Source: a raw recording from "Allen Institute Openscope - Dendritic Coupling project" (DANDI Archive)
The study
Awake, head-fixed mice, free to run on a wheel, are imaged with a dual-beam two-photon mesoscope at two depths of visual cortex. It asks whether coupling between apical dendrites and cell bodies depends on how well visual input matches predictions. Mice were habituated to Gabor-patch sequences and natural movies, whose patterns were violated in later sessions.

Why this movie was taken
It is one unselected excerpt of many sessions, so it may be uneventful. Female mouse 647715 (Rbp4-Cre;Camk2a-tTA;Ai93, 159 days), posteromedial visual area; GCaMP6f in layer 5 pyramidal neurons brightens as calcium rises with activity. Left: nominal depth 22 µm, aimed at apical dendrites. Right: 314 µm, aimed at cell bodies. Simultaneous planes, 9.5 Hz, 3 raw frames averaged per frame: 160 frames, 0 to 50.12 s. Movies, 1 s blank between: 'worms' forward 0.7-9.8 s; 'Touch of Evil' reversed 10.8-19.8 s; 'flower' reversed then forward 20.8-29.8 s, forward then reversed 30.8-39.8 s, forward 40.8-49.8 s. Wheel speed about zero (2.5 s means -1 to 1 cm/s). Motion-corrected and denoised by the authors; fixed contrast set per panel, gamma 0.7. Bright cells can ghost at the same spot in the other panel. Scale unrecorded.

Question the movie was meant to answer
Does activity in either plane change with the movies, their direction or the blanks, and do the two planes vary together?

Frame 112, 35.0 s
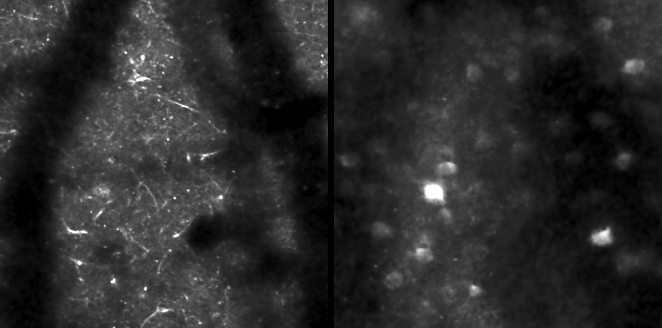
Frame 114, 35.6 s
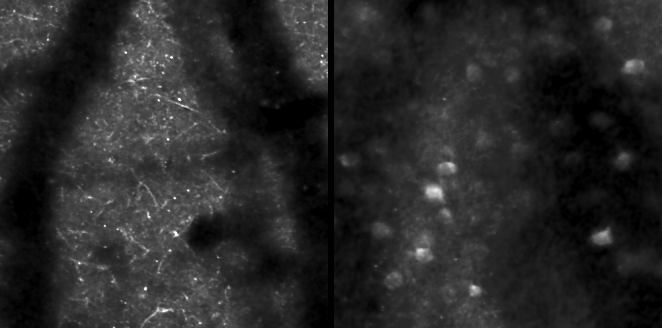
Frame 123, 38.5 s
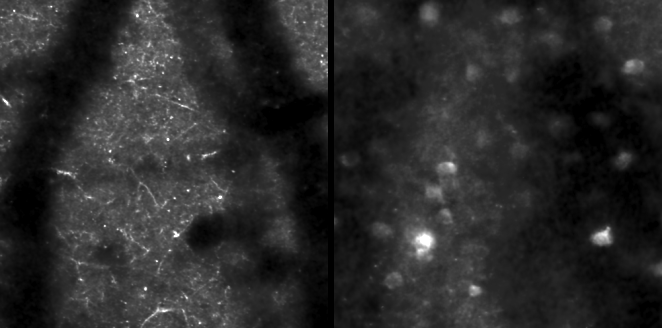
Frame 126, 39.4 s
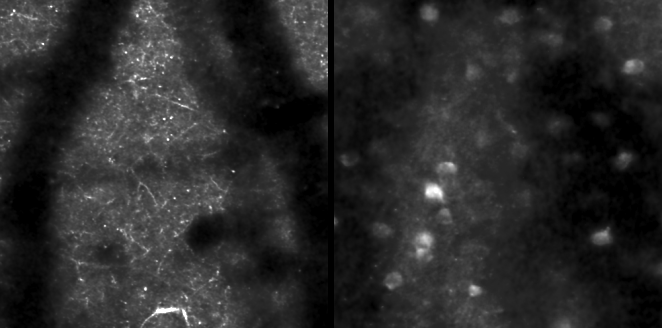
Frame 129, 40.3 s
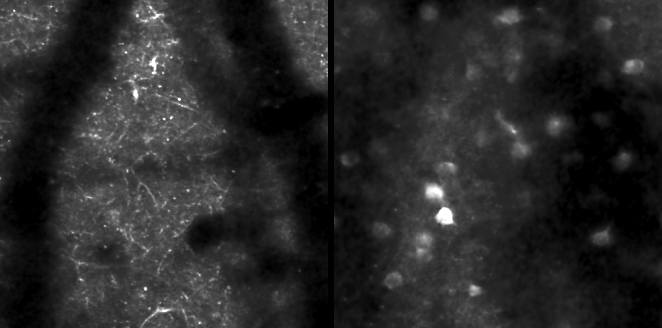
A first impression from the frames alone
One neuron may repeat its timing in two forward flower passes, with its tuft lit only the first time. Seen: the soma jumps at 34.7 s, 3.9 s after the fourth clip began playing forward. It rises again at 44.4-44.8 s, 3.6-4.0 s after the fifth clip began forward. The first rise reaches the display limit and its tuft cluster lights; the second is smaller and the cluster stays dark. The notes compared only the lower vessel-side soma between these passes. Inference: if this is the same scene, the drive repeated while soma-tuft coupling dropped, as with adaptation, expectation or a burst size near threshold. Against this, the cell also fired at 26.2 and 39.4 s, and at 43.5 s without a counterpart in the previous forward pass. The match was chosen after seeing the data.

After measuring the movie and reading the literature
Dark tuft follows a weaker cell-body event
In one mouse neuron the fine branches near the brain surface stayed dark when its cell body was less active (0 of 5 weaker events lit the main branch cluster, 5 of 6 stronger ones did), so the dark branches need no special effect of repeating the movie, and the apparent repeat of timing is no better than chance.

A layer 5 cell body fires strongly 3.87 s into one forward playing of 'flower' and more weakly 2.70 and 3.65-3.96 s into the next. A cluster of fine shallow branches lights with the first and not the second. This is in the pixels: tuft rise +161 against +4 and +4, noise 3.3.

The reader's inference has two parts. The first is repeated timing. Two random onsets in the window would match this well a quarter of the time, and 18% of other lags do as well for this cell. In an earlier session the aligned cell fired 2.75 s into forward flower, not at 3.9 s. The timing claim is therefore not supported.

The second is a loss of coupling. The measurements against my simpler account come first. In a third session this cell's largest event (dF/F proxy 4.32) came with almost no signal in the branches. In another, the left branches brightened once with a weak somatic event, and the tuft region once without the soma. At 39.4 s the left branches were dimmer than in a weaker event. Unclipped amplitudes and the connecting trunk could not be examined.

With those counted, the main cluster lit in 5 of 6 stronger events and 0 of 5 weaker ones, for one neuron in three movies. Within the main movie alone the size order has a chance of 1 in 15. Soma and branch rises coincide in two sessions; none of 151 circular shifts did as well in either. Leak from the soma directly beneath is excluded for the 7.6 s event by a control transient at 8.8 s. I infer that soma and branches are one neuron and that the second event was too small for a visible tuft signal, at about 60%. The mechanism is untested.

The rendering could have helped. Strong somatic events are clipped, frames were denoised and averaged in threes, and the cell's own optical ghost also vanishes in the weak events. The sharpness of the step may be partly instrumental.

The nearest paper opened, PMC6974354, already reports that about 40% of somatic events, mostly small, fade before the tuft in layer 5 of awake visual cortex, with coupling unchanged by visual stimulation. Movie-timed episodes of variable gain are also known. No paper on this dataset was found. What remains is one more example, with exceptions that raw data over all flower repeats could test.

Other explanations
1. Coupling change with repetition, adaptation or expectation. For: tuft on then off at similar movie time; in rec_15984586 a large S2 event lacks the tuft, so size alone may not decide. Against: the two somatic events are unequal; small events lack the tuft elsewhere too; the 39.4 s event, after the first, lights it; one pair only. About 10%.

2. Denoising, clipping or averaging makes the step. For: the authors' denoised frames were used; S2's own shallow ghost falls disproportionately too (+15 for soma +233, +1 for +138), and ghosts of all seven tested somata rise steeply at the top, partly from clipping. Against: several other cells' ghosts are measurable at rises of 80-160. About 15% as the main cause; it may also sharpen the step. Needs raw frames.

3. The cluster belongs to another co-active cell. For: deep soma T lies below and ghosts into the ROI at 20.5 and 23.0-23.3 s; ROI lights without S2 at 18.3 s in rec_15984610; no tuft in rec_15984586. Against: a T transient as large at 8.83 s gives no rise; two branch groups follow S2 in two sessions. About 20% (overlaps the others).

4. Stimulus-locked firing with variable gain. For: population similarity 0.395 at this lag (5.4% of lags equal or exceed it; 7.0% without soma V). Against: S2 alone is not significant; in rec_15984610 S2 fires 2.75 s into forward flower, like clip 5's first peak (2.70 s), not at 3.87 s. Untestable with three passes.

5. Drift, focus loss or splicing. Against: other branches and somata stay sharp at f138-144 and new branches light at f142-143.

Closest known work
Nearest: PMC6974354 (passages read). Same: L5 neurons, awake mouse visual cortex; about 40% of somatic events, mostly small, attenuate before the tuft; nearly all tuft events have a somatic partner; visual stimulation and running leave coupling unchanged; branch-specific events are rare and small. Differs: V1, sparse labelling, mostly GCaMP6s with GCaMP6f comparisons, no repeated-movie test. Left as new: nothing general; one PM neuron, plus the exceptions listed in novel_case.

PMC8397750 (passages read). Same: sparse movie-timed episodes, stable in time, variable in gain. Differs: V1 L2/3 somata, many repeats, no dendrites.

PMC10860604 (passages read): pattern violations in somata and apical dendrites, compartments from different neurons; discusses context-dependent coupling.

PMC10192216: abstract only, not opened. PMC6639136: not in the open collection, known here only as described in PMC6974354.

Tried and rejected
- Population, S2-only and V-only similarity between the two forward passes against other lags: population borderline (5.4%), S2 18%, V 52%.
- Onset coincidence across cells: 4 of 11 at true alignment, up to 5 of 11 at other shifts.
- Using the ghost to recover true somatic amplitude: abandoned, not linear.
- Soma T crosstalk as source of the 7.6 s tuft rise: rejected by the 8.8 s control.
- Dismissing rec_15984586 as misaligned: rejected after; it stays as one count against the size rule.
- Spots at (99,213), (76,231), (78,262) and (112,280), lit at 34.99 s but in no other S2 event: not counted as its tuft.
- dF/F in a check depends on an offset proxy, and its value for 4.4 s starts from the decay of an earlier event.

